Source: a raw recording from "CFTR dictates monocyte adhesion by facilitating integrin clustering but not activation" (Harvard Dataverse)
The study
The authors ask how the chloride channel CFTR, mutated in cystic fibrosis, bears on monocyte adhesion and on the integrins that mediate it. Flow-chamber recordings were collected on three days, with or without the chemokine CCL2 and with 0, 10 or 50 µM CFTR inhibitor.

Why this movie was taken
It is one field of the condition without inhibitor and without CCL2 (the latter inferred from folder and sheet labels). 'Adherence' names the assay, not the behaviour of each cell. The sheets label the run '5P10I'; the paper describes a chamber coated with P-selectin and ICAM-1. Monocyte source is not recorded for this assay; other folders use human blood monocytes. Single greyscale panel, transmitted light with DIC-like relief, no fluorescence; integrins are not labelled. Dark bands at top and bottom appear to be channel walls. 512 x 512 px, about 0.97 µm per pixel (inferred); 30 raw frames, 0.1 s apart (inferred), 0 to 2.9 s, fixed contrast, no registration or shading correction. Shear stress and time since flow began are unknown; cell density varies between fields. No addition during the movie is recorded.

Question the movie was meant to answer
How do individual monocytes behave at the coated surface under flow in this condition, and which, if any, stay in place over the recording?

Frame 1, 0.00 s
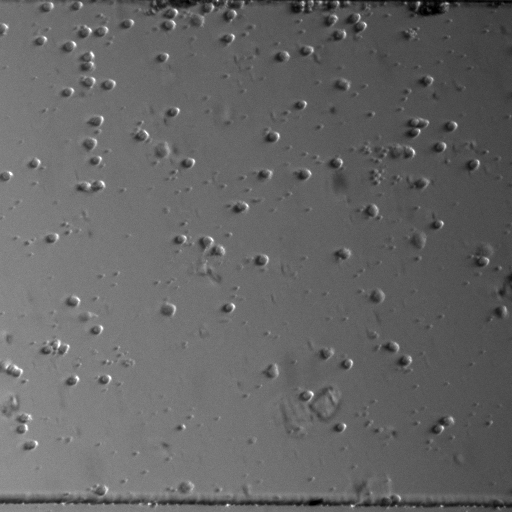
These monocytes lie in a flow chamber whose floor, according to the paper, presents P-selectin and ICAM-1, standing in for inflamed endothelium. In other work, leukocyte PSGL-1 forms fast, load-bearing but short-lived bonds with P-selectin, so a cell under flow tethers and rolls as bonds break behind it and form ahead. Firm arrest needs β2 integrins (LFA-1, Mac-1) to extend and grip ICAM-1. Chemokines such as CCL2 trigger that switch through CCR2, talin and kindlin, but in neutrophils P-selectin alone can also extend the integrins near ligated PSGL-1 in under a second (PMC9692129). Here CFTR is uninhibited and CCL2 is absent, so the field probes baseline capture and any integrin holding that selectin contact itself may prime.

Dozens of cells, roughly 10 to 13 µm across, already occupy the surface, mostly alone but some in pairs or small clusters. Most are compact and rounded, with sharp relief in one focal plane, which fits cells at the coated floor that have not broadly spread. A few larger, blurred cells lie out of that focal plane or are flatter in relief; one frame cannot say whether they are attached. The many much smaller bodies could be platelets or cell fragments; nothing here identifies them. Cells also crowd along one chamber wall, where flow is slower.

A single frame cannot separate rolling, arrested and merely settled cells; displacement over the next three seconds will.

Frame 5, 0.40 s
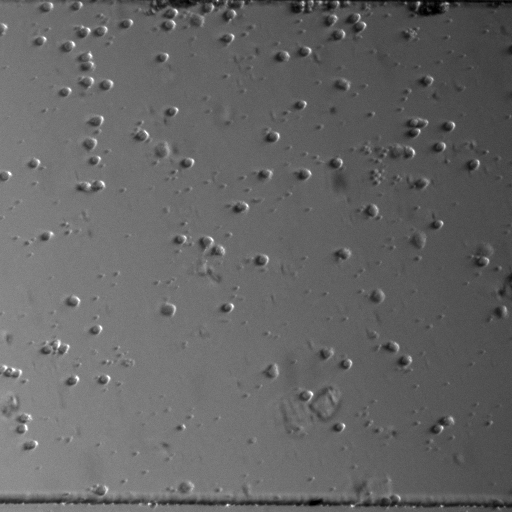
Many of the smaller, smooth, round monocytes are rolling slowly, all in the same direction, while neighbouring cells hold still. Most rollers advance only about 0.5 to 2.5 µm in 0.4 s, a few µm per second, whereas the larger granular cells and the small bodies on the floor keep their places, ruling out stage drift. Such slow travel fits P-selectin bonds breaking at the rear as others form ahead, though the bonds are not visible.

One lone cell shows how uneven this can be. It creeps about 1 µm in 0.3 s, looks drawn out along the flow, then jumps nearly 4 µm within one frame interval, mostly downstream but partly across the flow. Rolling neutrophils make such microjumps when a load-bearing tether breaks (PMC4928115), and that is the likely cause here, with the sideways part suggesting a swing onto an off-centre anchor. A blurred body beside the surface cells is gone by 0.1 s, probably a suspended cell carried off by the flow.

The stationary cells could be held by integrin on ICAM-1 or by longer-lived selectin tethers; 0.4 s is too short to call them firmly arrested.

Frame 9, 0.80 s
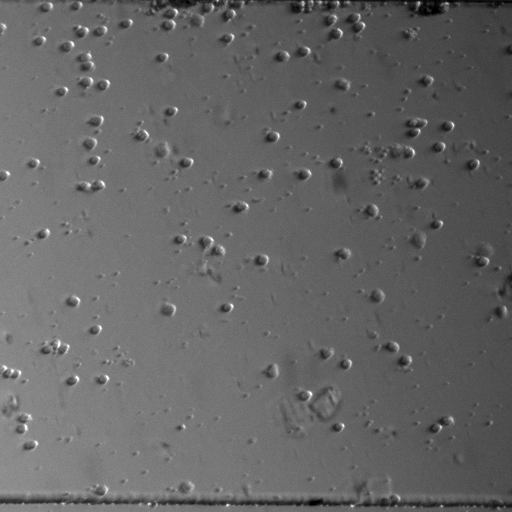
The monocytes keep sorting into slow rollers and holders, and the rollers differ in pace. Two cells in the downstream part of the field, about a sixth of the way across the channel from the crowded wall, each advance roughly 3 µm in 0.4 s. One does so in fairly even steps of 0.7 to 1.0 µm, the other quickly at first and then more slowly, while many other round cells move 1 µm or less. Without CCL2, such spread probably reflects how many selectin bonds each cell carries and how long they last, though local coating density or β2 integrins slowing some cells would look similar.

The cell that jumped at 0.4 s advances another 4 µm while shifting 2 to 3 µm across the flow, and ends close to a row of small bodies fixed to the floor. Its sideways motion began with the jump, before it reached them, so a pivot on an off-centre tether, as seen in rolling neutrophils (PMC4928115), is likelier than a collision; the bonds cannot be seen.

Many granular cells and a touching pair hold their places, and I see no surface cell released. At 0.8 s they have resisted flow for longer, which favours stable attachment but does not show that integrins are responsible.

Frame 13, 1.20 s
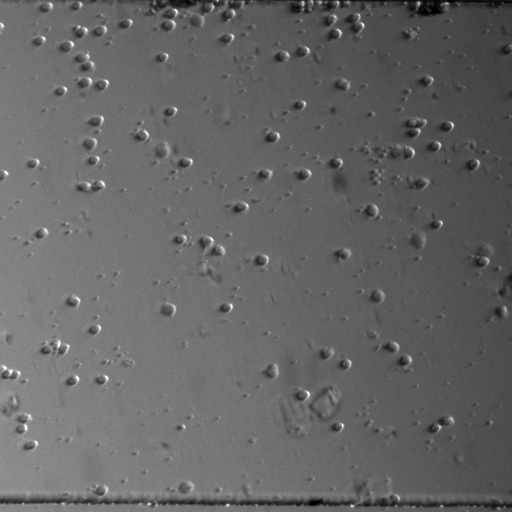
Rolling continues in stop-and-go steps, and one smooth, round monocyte beside a cluster of cells shows it clearly. It hardly moves until 1.0 s, slips roughly 2.5 µm downstream between 1.0 and 1.1 s, then creeps on by about 1 µm. A pause followed by a slip is what I would expect if one or a few P-selectin bonds briefly carry the load, fail, and new ones take over, though an uneven coating could also trap and release the cell.

Two of the fastest rollers meanwhile brake sharply. The cell that jumped earlier falls from about 4 µm per 0.4 s to 2 µm as it comes up against the small floor bodies, and another, with no such body ahead, falls from 3 µm to 1 µm. More or stronger selectin bonds could do this, and so could β2 integrins beginning to grip ICAM-1; the floor bodies may simply block the first cell.

In one touching pair, one cell advances about 2 µm while its partner does not move, so cells micrometres apart, under nearly the same flow, are held differently. Many granular cells still keep their places and none visibly lets go. Their hold now spans 1.2 s, but whether integrin provides it remains open.

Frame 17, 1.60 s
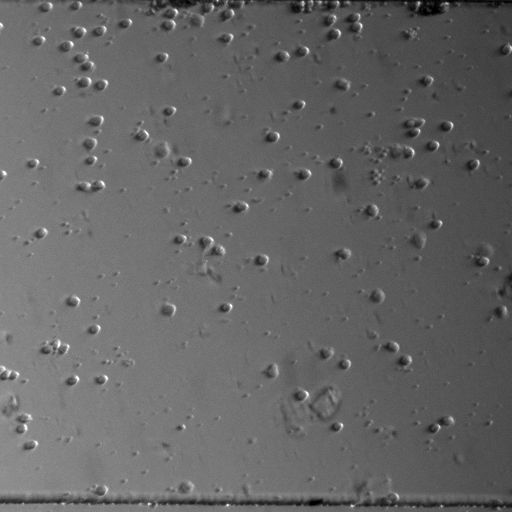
Slow rolling continues, and a short string of about three monocytes near the downstream edge of the field travels as a unit. The string slides about 1.5 µm in 0.4 s with its spacing nearly unchanged, while a compact cluster of similar cells only tens of micrometres away stays put. The string's members are probably stuck to one another and share the drag. In other work leukocytes bind each other through L-selectin and PSGL-1, but cells simply rolling at the same pace would look alike over so short a time.

A lone smooth cell above a touching pair advances roughly 2.5 µm, and most of that comes in two steps, about 1.2 and 0.7 µm, after 1.4 s. Its load therefore passes unevenly between bonds, with a partial slip rather than a free jump. The pair below it does not move.

The large granular cells keep their places through 1.6 s and no surface cell visibly detaches. The two rollers that braked by 1.2 s now gain under 1 µm each. They still creep, which the holders do not, so this is slowing without a completed switch from rolling to arrest, and baseline integrin engagement remains undecided.

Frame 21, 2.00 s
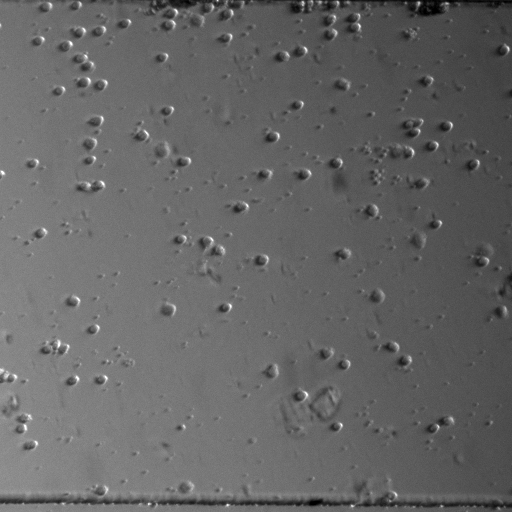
The monocytes are still split between slow rolling and holding, and contact with neighbours does not by itself fix which they do. In a group of three round cells in the upstream part of the field, two slip about 1 to 2 µm downstream while the third, touching or nearly touching them, stays put. That cell probably has stronger or more numerous bonds to the floor, and any link between the cells is too loose to hold them together.

The string near the downstream edge moves on about 2 µm, but its trailing cell also shifts 2 to 3 µm across the flow. Linked cells swinging around an off-centre tether could do this, though the leading cells are leaving view, so the link remains unproven. At the less crowded wall, a cell that had been still leaves its place just upstream of a partner pressed against the wall. It moves about 2 µm downstream and 1 to 2 µm away from the wall, as if starting to pivot around that partner.

A lone roller near the crowded wall gains nearly 4 µm, so rolling has not slowed overall. The large granular cells now hold through 2.0 s, with no visible detachment or clear roller-to-arrest switch.

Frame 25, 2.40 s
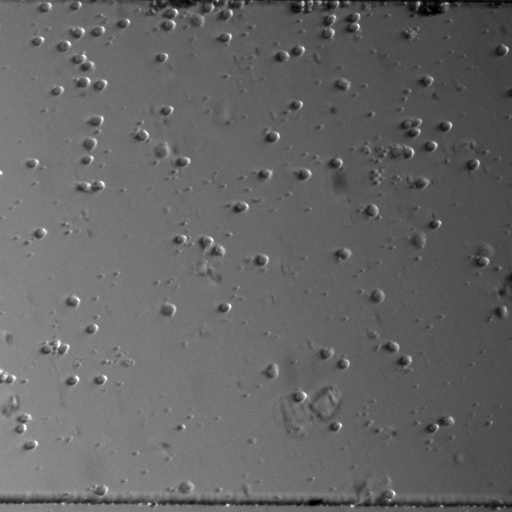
The monocytes keep rolling slowly on short-lived bonds, and one roller is now closing on a cell that holds. Near the crowded wall, a smooth cell advances about 2 µm toward a larger neighbour just downstream, which does not move, so the gap between them narrows to a few µm. In other work, adherent leukocytes can slow or catch passing ones through L-selectin and PSGL-1, but these two have not clearly touched.

The lone smooth cell above the touching pair, which was creeping at 1.6 s, gains another 2 to 3 µm in small steps. Its sustained motion suggests that its bonds are still turning over and have not handed over to firm integrin adhesion. The pair below it stays fixed.

The large granular cells now hold through 2.4 s. I see no surface cell released, no new cell captured from the stream and no clear arrest, so what holds the stationary cells remains undecided.

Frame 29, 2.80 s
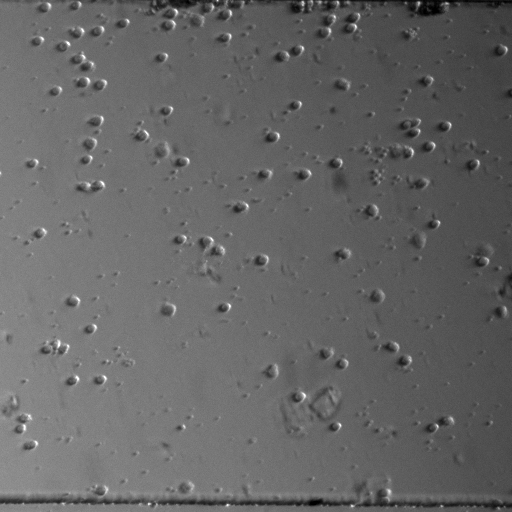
The short string of monocytes at the downstream edge has lost its hold, the first clear release of surface cells here. Its visible members were still on the floor, creeping, at 2.7 s and are gone by 2.8 s. Clearing the edge needed more than 10 µm in 0.1 s, over 100 µm/s against the few µm/s of rolling, so the flow probably swept them off when too few selectin bonds remained. Leaving together strengthens the idea that the cells were linked: joined cells share drag, and once the anchoring bonds fail the rest follow. Whether they retethered beyond the field is unknown.

The pair at the less crowded wall gives a second sign of cells holding one another. Its outer cell swings on around a partner that stays against the wall, slipping about 3 µm in the last 0.1 s without coming away, so the two probably adhere to each other.

Elsewhere rolling persists. Two cells near the crowded wall advance about 3 µm, while many others move 1 µm or so. The roller nearing a larger neighbour gains only about 1 µm and has not clearly touched it. The large granular cells and the compact cluster have now held for 2.8 s. Some cells therefore resist this flow without CCL2, but neither integrin engagement nor a roller-to-arrest switch is shown.

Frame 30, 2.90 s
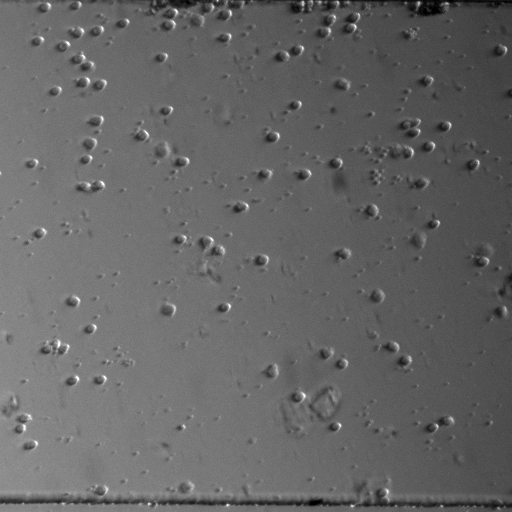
The monocytes stay in the same two states over this last 0.1 s, with slow rollers on the floor and other cells holding. A roller at a few µm per second covers only a few tenths of a micrometre in this time, so most barely shift. The exception is the outer cell of the pair at the less crowded wall, which slips another 1 to 2 µm downstream while its partner stays against the wall. It is still swinging around that partner, so the bonds that held it upstream have probably failed while the contact between the two cells persists; those bonds cannot be seen.

The large granular cells and compact cluster have now held for 2.9 s, and no further cell visibly lets go. Some monocytes therefore keep their places without CCL2 or CFTR inhibitor, while others roll and a few detach. Whether integrin on ICAM-1 or long-lived selectin bonds hold the stationary cells would need blocking antibodies or a longer recording; CFTR's part needs the inhibitor conditions.

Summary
These monocytes probably meet the flow with two kinds of hold: short-lived bonds, such as PSGL-1 to P-selectin, that let a cell roll, and longer-lived attachments that keep others in place. Of 86 cells followed from 0 to 2.9 s, 34 advance 1.5 µm or more, all in the same direction and mostly at about 1 to 4 µm/s, while 48 shift less than 0.5 µm and the small floor-bound bodies stay put. Rollers pause and slip (one cell at 1.0 to 1.1 s), as expected when few bonds share the load. Some roll out of view at the downstream edge, and another rolls in from upstream, nearly all in view by 1.6 s. A short string slides together, swings across the flow mainly from 1.6 to 2.0 s and is swept away between 2.7 and 2.8 s. From about 1.6 s a cell at the less crowded wall pivots around a partner that holds.

Most larger, blurred cells never move, so they are not freely suspended; one blurred body leaves by 0.1 s. Several smooth, round cells hold as well as the granular ones.

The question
The movie answers this partly. It shows that behaviour is mixed without inhibitor or CCL2: many monocytes roll slowly, many stay in place throughout, and a string lets go. Comparing 0.00, 0.80, 1.60, 2.40 and 2.90 s separates rollers from holders, and 2.70 to 2.80 s shows the release. Holders include large granular cells, a touching pair, a compact cluster and several lone smooth cells. The balance varies between fields: counted the same way, about 30% of cells roll here, about two thirds in another field of this condition, and about 5% in a denser field with CCL2. Single fields cannot establish a CCL2 effect.

It does not show whether holding is firm arrest. It lasts only 2.9 s at unknown shear, some cells may have settled earlier, and integrins are unlabelled. CFTR's role needs the inhibitor fields compared in number.

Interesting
1. Some rollers slow. A lone cell in the downstream part of the field advances about 9 µm by 0.8 s, then roughly 2, 0.5 and 0.4 µm over the next three intervals; another goes from about 3 to 1 µm per interval and then to 0.3 to 0.4 µm. Integrin engagement could brake them, since in neutrophils P-selectin contact alone extends nearby β2 integrins in under a second (PMC9692129), but small floor bodies beside the first could obstruct it. The slowing is fairly sure, since other cells speed up, which argues against falling flow; the cause is not. Both still creep, so neither is shown to arrest. Test: longer tracking with β2-integrin blockade.

2. Larger, granular or blurred cells mostly hold, while rollers are mostly smooth and round. The holders could be activated, spreading or dying cells, or another leukocyte type. I am moderately sure of the trend, which has exceptions. Test: viability dye, CD14 and CD66b staining, and focal sectioning.

3. The string's shared sliding and departure, and the wall cell's swing around its partner, suggest that bound cells share drag and fate. I am moderately sure they were linked, though the string was partly outside the field, and touching cells elsewhere slide past one another. Test: block L-selectin or PSGL-1 and compare string frequency and release, using a wider field.

